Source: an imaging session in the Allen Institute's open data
# Inhibitory cells of visual cortex before and after a mouse starts to drink

For ten minutes a mouse sat before a striped screen and left its water almost untouched. Each time the stripes turned, a drop was delivered. Through the first 78 turns the spout registered six licks. At the 79th the mouse began to drink, and it licked 667 times in the remaining five minutes. The same inhibitory neurons of primary visual cortex therefore met the same stimuli in two very different states.

Most of them stepped up to a higher level of activity when drinking began, while a small group just under the brain surface sank more gradually. Their visual responses changed surprisingly little. In both states a turn of the stripes caused a brief burst and then about three seconds of lowered activity. In both, the cells carried a pattern that identified the motionless picture, and this pattern lasted as long as the picture stayed.

## The circuit and the experiment

Cortical inhibition comes from several families of cells. Broadly, parvalbumin cells restrain the cell bodies of excitatory neurons and somatostatin cells restrain their dendrites. VIP cells mostly inhibit other inhibitory cells, and neurogliaform cells, common in layer 1, supply a slow, diffuse inhibition. These families receive both visual input and signals about the animal's state, in different proportions.

In this 16-week-old female mouse, the calcium indicator jGCaMP8s was targeted to all inhibitory families together, so any family named below is a guess. Two-photon imaging covered a patch 400 µm wide at eight depths, from 32 to 302 µm, about 9.5 times a second. The account rests on 458 cell bodies with clear signals, counting once any cell seen at two depths. Response sizes are percentages of each cell's average fluorescence while the mouse was still, after subtracting the glow of the surrounding axons and dendrites, the neuropil.

The session is the opening stage of training for a change-detection task (Garrett et al., 2020, eLife). A static grating fills the screen and turns by 90° every 6 to 12 seconds. Here it turned 120 times, and water followed about 0.12 s later whatever the mouse did.

After a restless first minute came a nine-minute still period, with 71 changes, in which the running wheel moved 2% of the time. In the drinking period, with 41 changes, the wheel moved 32% of the time, rocking without forward progress. Licking quickly became economical. Between the first and last 14 of these trials, licking in the two seconds before a change fell from 1.9 to 0.3 per second, while licking just after it stayed near 5 per second. The cue could have been the grating, the valve or the drop. Why drinking began is unknown; this stage is also used to position the spout, which may have been moved. No pupil or eye measurements were available, so arousal is inferred from behaviour.

## 1. Most inhibitory cells step up when drinking begins

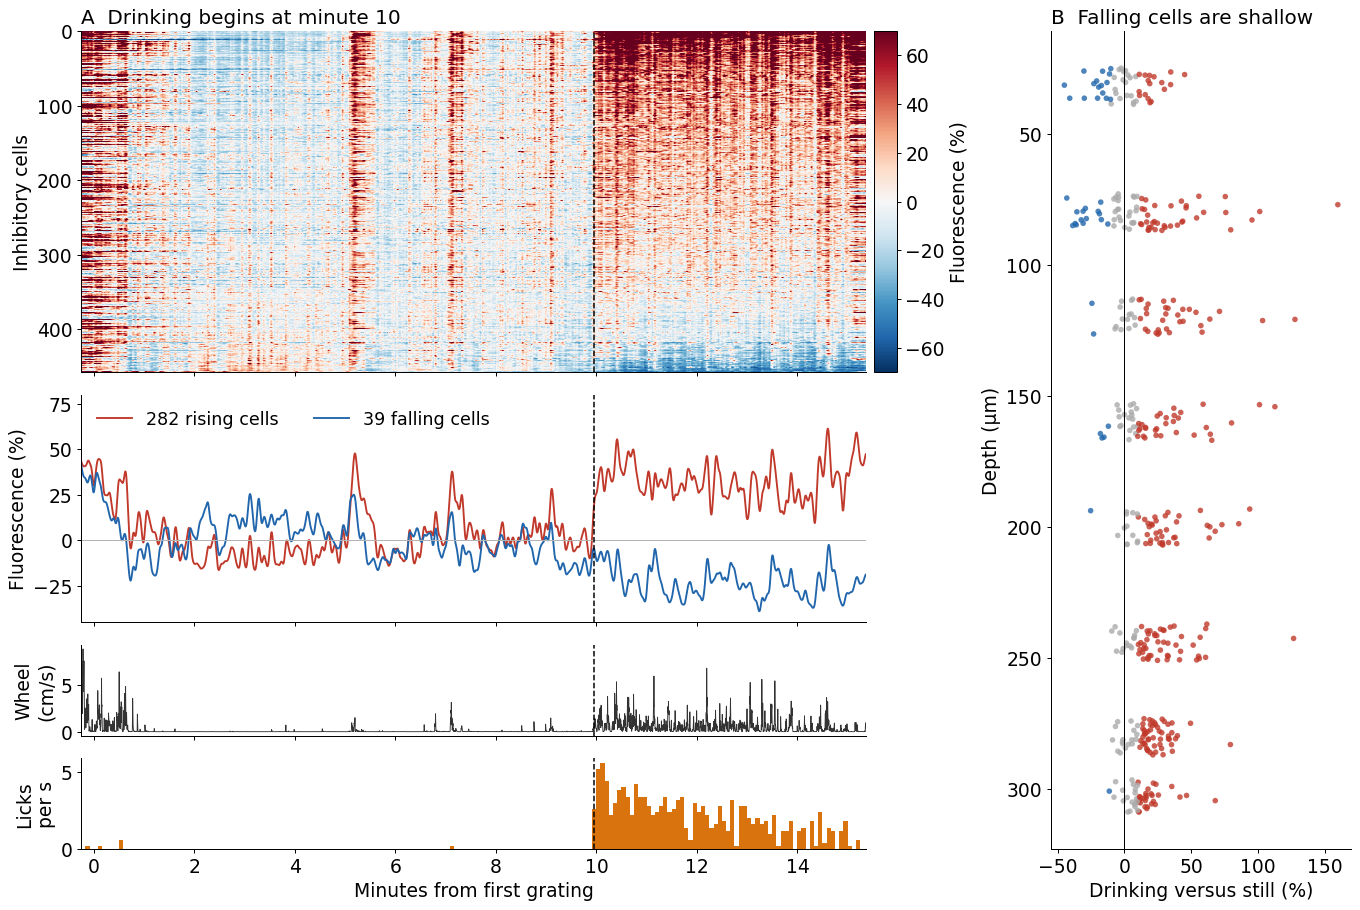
Of the 458 cells, 282 (62%) were more than 10% brighter during drinking than during stillness. The median cell gained 16%, and one in twenty gained more than 60%. The rise took seconds (panel A). From the minute before the switch to the minute after, the median cell gained 19%, against at most 11% at comparison points within either period. The neuropil gained only 3%, and the focus drifted by no more than 4.5 µm over the session.

Much of the rise goes with movement. In the 29 seconds of the drinking trials that were free of licks and wheel motion, the rising cells stood a median 13% above their still level, against 25% overall. The population was also elevated in the restless first minute, when the mouse hardly licked.

The probable cause is general arousal. In other mice, cholinergic axons in cortex stay active through sustained movement, while noradrenergic axons follow brief pupil dilations (Reimer et al., 2016, Nature Communications). A sustained input of the first kind would produce a plateau like this one. Nothing here requires a signal specific to water.

## 2. A superficial minority sinks

Thirty-nine cells lost more than 10% of their fluorescence during drinking, with a median loss of 20%. They lay mostly in and just below layer 1 (panel B above). They made up 24% of the cells at 32 and 80 µm (31 of 128), but only 2% of deeper cells (8 of 330). Rising cells were found in the same planes, and the local neuropil did not dim.

These cells move in opposite directions on two time scales. From second to second, 36 of the 39 rose and fell with the rest of the population. During a bout of fidgeting at minute five they brightened along with the others. In the half-minute afterwards, however, 32 of them dropped below their earlier level. The group's median was 14% down, while the other superficial cells remained 4% up. After bouts at minutes seven and nine the contrast was weaker: the group dipped by 10 and 13%, its neighbours by 4 and 5%. One guess is that arousal excites these cells quickly and suppresses them slowly, although at the restless start of the session they stayed bright until the mouse began to settle.

This finding is less secure than the rise. The group was already 11% down in the minute before the first drink, and the focus at 80 µm shifted by about 3 µm around the switch. After allowing for each cell's earlier downward trend, 22 of the 39 still fell by more than 10%, so slow fading or drift may explain nearly half of the group.

Known cell types could fit. Bugeon et al. (2022, Nature) found that putative layer 1 VIP cells and one neurogliaform subtype are more active in resting states, unlike their close relatives. They also found that rest-preferring subtypes express more inhibitory acetylcholine receptors. Slow cholinergic inhibition is therefore a reasonable guess. If it is right, arousal changes which cells inhibit the dendrites in layer 1.

## 3. In the still mouse, shared surges outweigh the stimulus

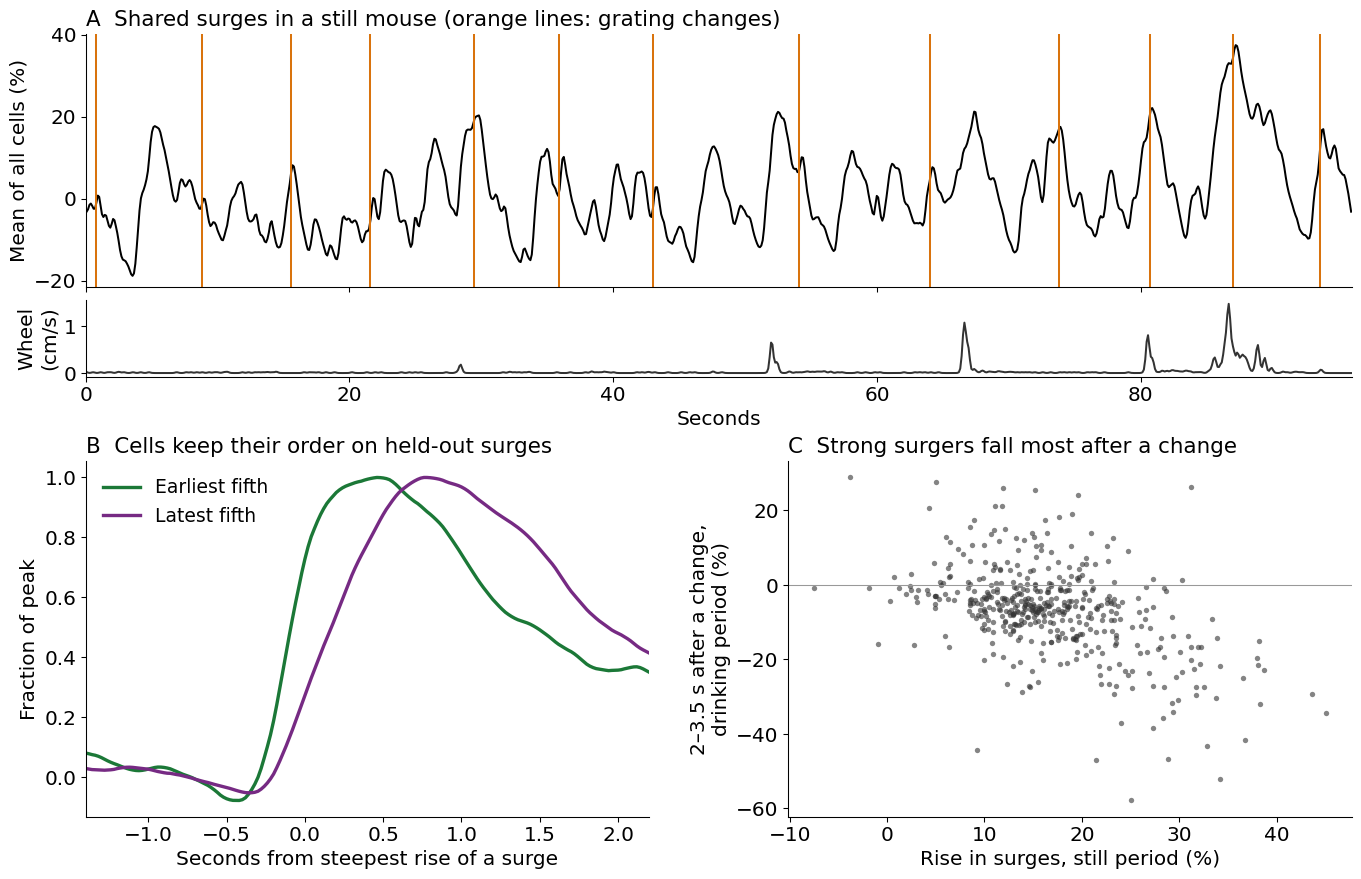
Even in stillness the inhibitory population was far from steady. About seven times a minute it surged for roughly two seconds, with no change on the screen to trigger it (panel A). The 65 surges averaged 17%, more than twice the response to a grating change, and 454 of the 458 cells rose with them. The average response to changes accounted for only 9% of the variance in the population's second-to-second activity. Thirty-seven surges came with no detectable wheel movement, and these were almost as large, at 16%.

Cells joined a surge in a repeatable order. The earliest fifth, chosen on half of the surges, led the latest fifth by 0.26 s on the other half (panel B). Each cell's lead or lag also carried over into the drinking period (rank correlation 0.71). Leaders tended to lie deeper than followers, by roughly 80 µm. They also responded more to grating changes, by a median 8.5% against 2.5%, whereas followers gained more during drinking.

The surges are probably small arousals, of the kind that pupil size reveals in quiet mice (Reimer et al., 2016). One guess is that the leaders are driven by fast local excitation and the followers by slower modulatory input. Differences in how cells handle calcium could add to the lag. Unseen eye movements across the stripes could also start some surges.

## 4. A change brings a short burst and a long trough

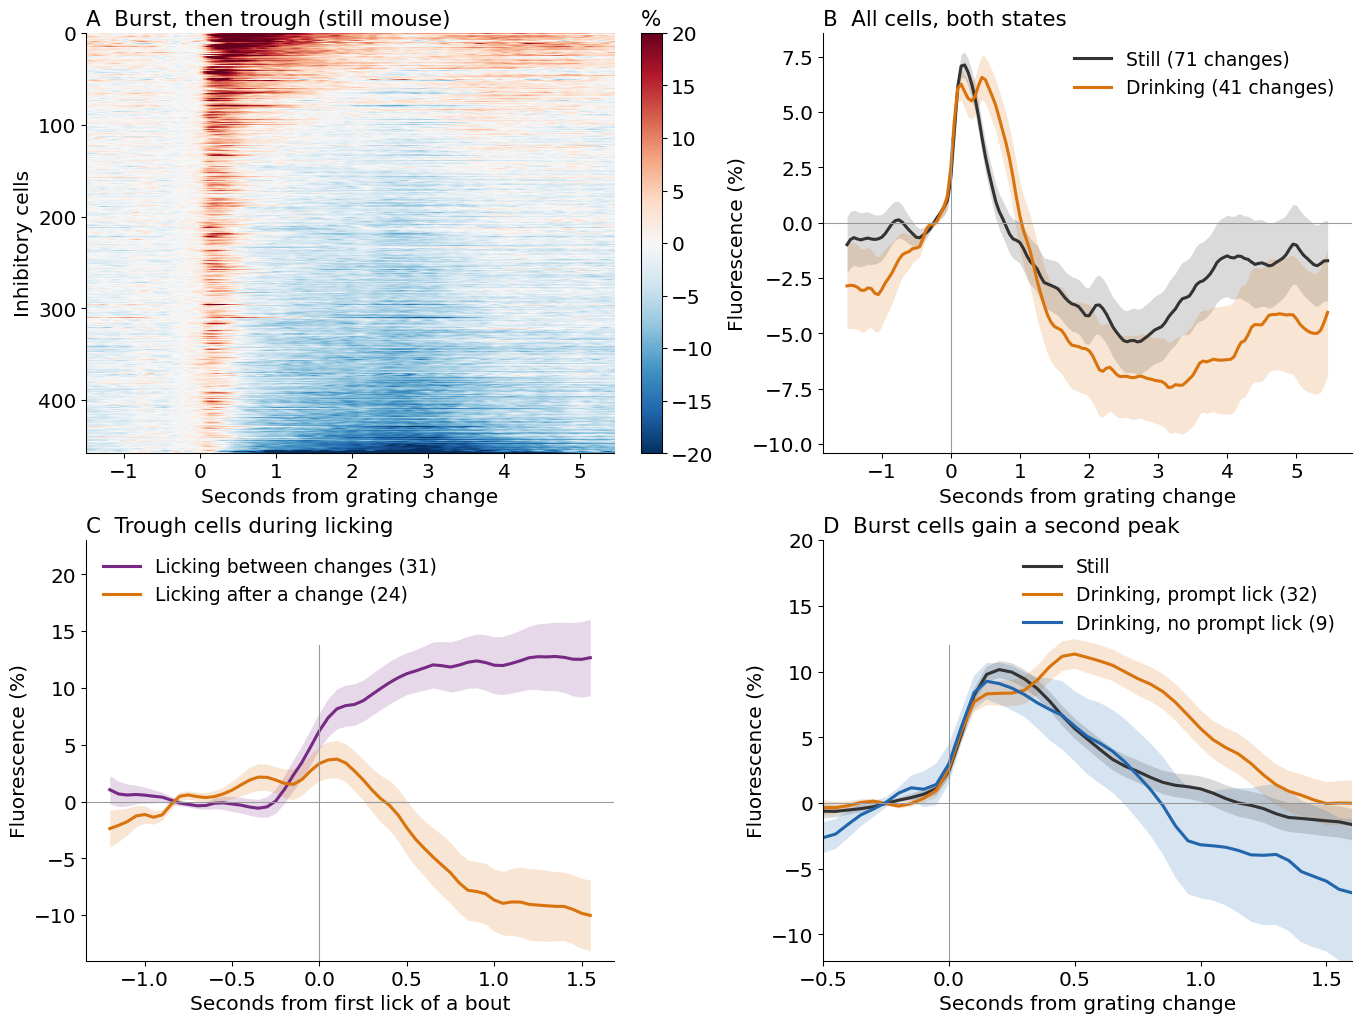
In the still mouse, 301 cells (66%) brightened reliably within 0.35 s of a change, compared with the same activity at shifted times. This burst reached half its height within about 0.1 s and peaked at 0.2 s, at 7% averaged over all cells. It recruited 79% of cells at 32 µm, 45% at 120 to 200 µm, and 83% at 244 µm and below. The deep cells lie closest to the main thalamic input, which probably explains their share.

Then the population fell below its starting level, reaching −5% at 2.7 s (panels A and B; shading shows standard errors). Between 2 and 3.5 s, 219 cells (48%) were reliably suppressed and only 14 were elevated. Cells with a trough but no burst were commonest at 120 µm, where they made up 52%, and rare at 302 µm, at 4%. Because the trough appeared in a mouse that was not licking, it does not depend on consuming the reward, though the water valve opened at every change.

The trough looks like an interruption of the shared drive. Surges began 4.4 times a minute between 0.6 and 2.5 s after a change, against an average of 9.8 later in the interval, although their rate dipped again at 4 to 5.5 s. The cells that surged most during stillness fell furthest after changes during drinking (rank correlation −0.43; panel C of the previous figure). Dilating blood vessels can also dim fluorescence with this timing, but should dim a cell by a similar proportion whatever its activity. Here the top of a trough cell's range fell by 9% and the bottom by only 2%, which suggests that vessels play only a small part.

The trough even prevailed over licking (panel C). When the mouse began a bout of licks between changes, trough cells rose by 12%. When it began one just after a change, they fell by 8%, although those bouts contained more licks, eight against three in the first 1.5 s.

Other work shows that high-contrast gratings suppress VIP cells (Millman et al., 2020, eLife) and the related Sncg family (Bugeon et al., 2022). A plausible mechanism is that each fresh grating recruits inhibitory cells that silence these arousal-sensitive neighbours, which recover as the visual drive adapts. The slow recovery resembles a ramp towards the next change. Since it occurred before the mouse was taking the water, it is poor evidence of reward anticipation.

## 5. Drinking adds a second peak without enlarging the first

One might expect the burst to grow once each change brought water that the mouse actually drank. It measured 6.5% during stillness and 5.8% during drinking, a difference well within trial-to-trial variation. Largely the same cells produced it (correlation across cells 0.73). The burst simply rode on the raised baseline.

What drinking added was a second peak at about 0.5 s, near the time of the first lick. Between 0.5 and 1 s, 125 cells responded more than they had during stillness and 24 responded less. In that window, burst cells averaged 2.8% in the still mouse and 9.2% on the 32 drinking trials with a prompt lick, meaning one 0.3 to 1 s after the change. On the nine drinking trials without one, they averaged 1.6% (panel D).

On these few trials, the second peak seems to follow the act of collecting water. It is not a general licking response, because its distribution across cells was unrelated to that of licks between changes (correlation 0.01). Reward is known to activate VIP cells throughout cortex (Szadai et al., 2022, eLife), and that signal may contribute. However, 98 of the 125 cells were visual burst cells (78%, against 66% of all cells), and the peak grew with wheel movement (rank correlation 0.38 across trials). A movement that shifts the eyes and refreshes the image would explain it equally well. Every change was rewarded, so this session cannot separate the two.

## 6. The cells distinguish gratings of the same orientation

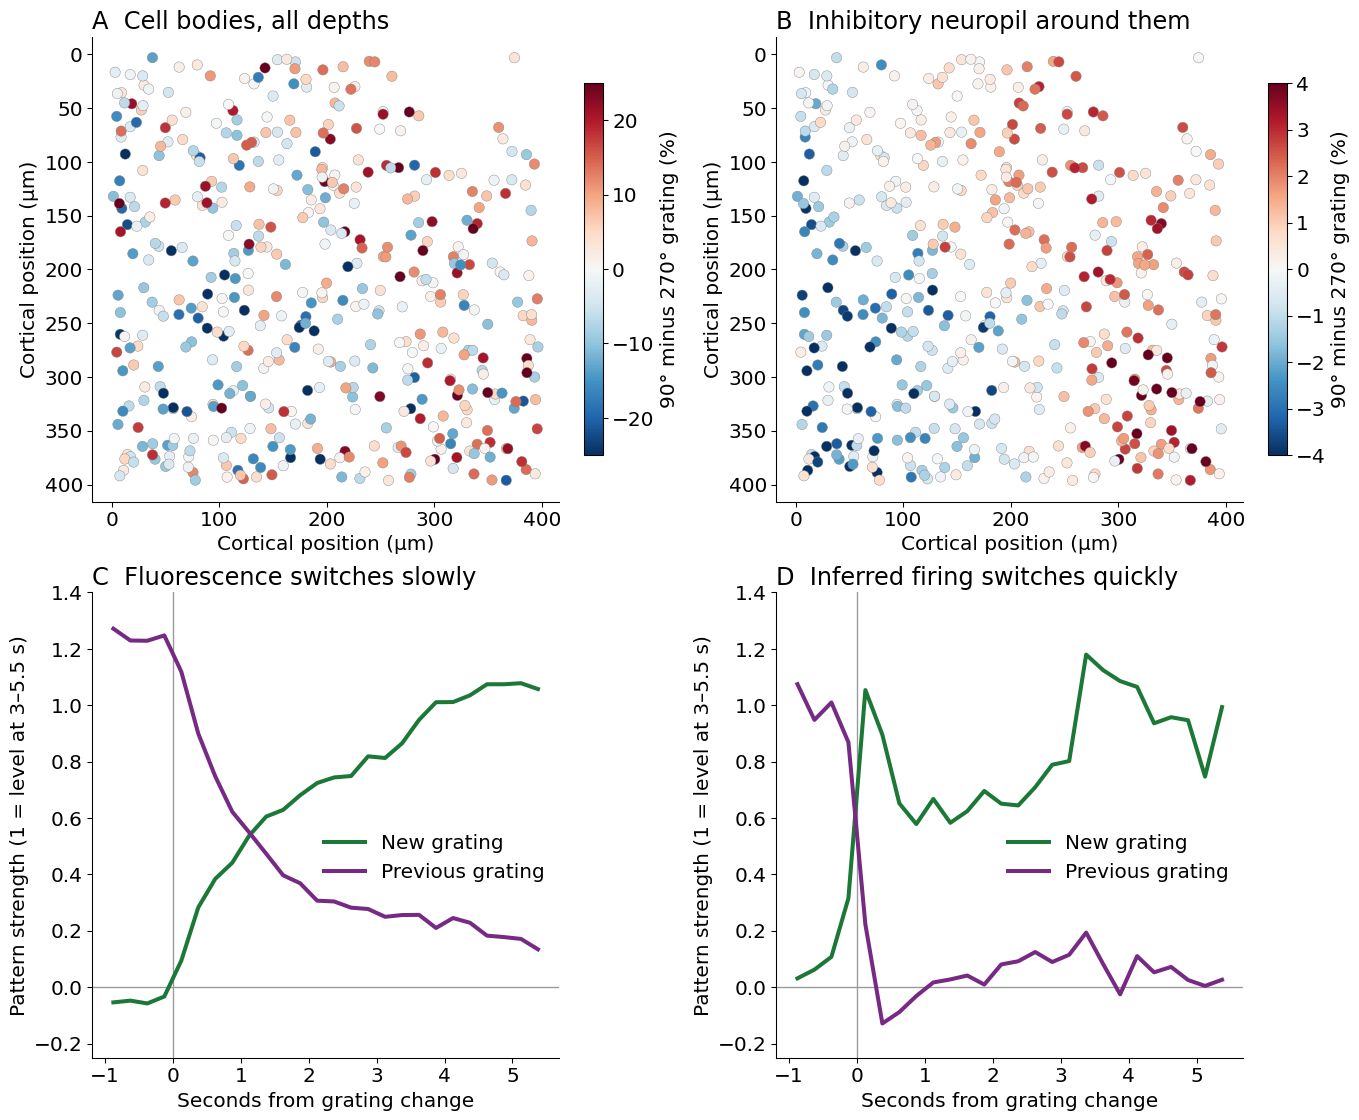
The screen showed four gratings, at 0°, 90°, 180° and 270°. These form two pairs of twins, since a static grating turned by 180° keeps its orientation and presumably differs only in where its light and dark bars fall. Inhibitory cells are usually described as weakly selective, and a cell that signalled only orientation would treat twins alike.

Yet 2 to 5.5 s after a change, 296 cells (65%) distinguished at least one pair of twins once the shared fluctuations were set aside. Even with those fluctuations left in, 246 did. With the stimulus sequence shifted in time, typically none did. Selective cells differed between twins by a median of 11 to 13%. They were commoner at 244 µm and below (79%) than at 120 µm and above (51%).

Together the cells identified which of the four gratings was on the screen in all 111 held-out trials. The pattern also survived the change of state: a readout based only on the still period was right on 39 of 40 drinking trials.

For the 90° and 270° twins, preference formed a coarse map (panels A and B). On one side of the patch, 60 of 78 selective cells preferred 270°. On the other, 71 of 102 preferred 90°. Preference correlated with position at 0.31 in cell bodies and 0.72 in the inhibitory neuropil. The cells' gradient persisted when the neuropil was deliberately over-subtracted. It was absent at 32 µm, and the other pair of twins produced no comparable gradient.

The likeliest explanation is the cortical map of visual space. The bars are broad, about 12° in the published protocol for the next training stage, so one side of the patch may face a dark bar while the other faces a light one. Inhibitory cells that pool their neighbours would average away orientation but keep this local brightness signal. Mouse visual cortex also contains domains that favour light or dark (Tring et al., 2022, Nature Communications), which could contribute. Receptive fields were not measured, so both explanations remain untested.

## 7. The pattern arrives with the burst and then holds

Responses to unchanging images usually fade, but the pattern that separated twins persisted. In the fluorescence of the cell bodies it even seemed to grow (panel C). Relative to its average at 3 to 5.5 s, it stood at about 35% after half a second, 70% after two seconds and 110% after five. The previous grating's pattern faded slowly, and the new one overtook it only at 1.1 s.

Most of this slowness probably belongs to calcium, which accumulates in a cell body and takes time to clear. In the firing inferred by discounting that decay, the new pattern was at full strength during the burst, and the old one was gone within 0.4 s (panel D). The first 0.35 s were enough to identify the new twin on 95% of trials, where chance is 50%. The neuropil showed a similarly quick handover without any such allowance, keeping only a tenth of the old pattern at 0.4 s. The burst therefore already reports which picture has appeared.

In inferred firing, the pattern then sank to about two-thirds of its late strength during the trough and recovered after three seconds. These cells evidently keep receiving picture-specific drive for as long as a grating stays. Small eye movements that refresh the image could help to sustain it.

Little of the previous picture survives beyond the calcium it leaves behind. Fluorescence revealed which twin had come before on 90% of trials at 2.5 s and 71% at 5.5 s. In inferred firing, accuracy for the previous twin at 2 to 3 s dropped to 66%, while accuracy for the current twin stayed at 86%. The remainder could be a faint memory or leftover calcium. Nor did the time spent on the previous grating measurably alter the next burst (rank correlation −0.12).

## What this session adds

In this one mouse, inhibitory cells in the upper layers of visual cortex combined three signals. A shared state signal, the largest, lifted most cells and may have depressed a superficial few over tens of seconds. A change signal arrived within a tenth of a second and then interrupted the shared activity for about three seconds. A pattern that specified the picture, probably through the local placement of its bars, arrived with the burst and lasted until the next change.

The start of drinking moved the first signal strongly and added a lick-related peak, but left the initial burst and the picture pattern largely intact. The switch happened only once, so arousal, movement, water intake and elapsed time cannot be fully separated. Over these five minutes of drinking, the mouse's licking sharpened with no detectable strengthening of the inhibitory cells' first response to the change.

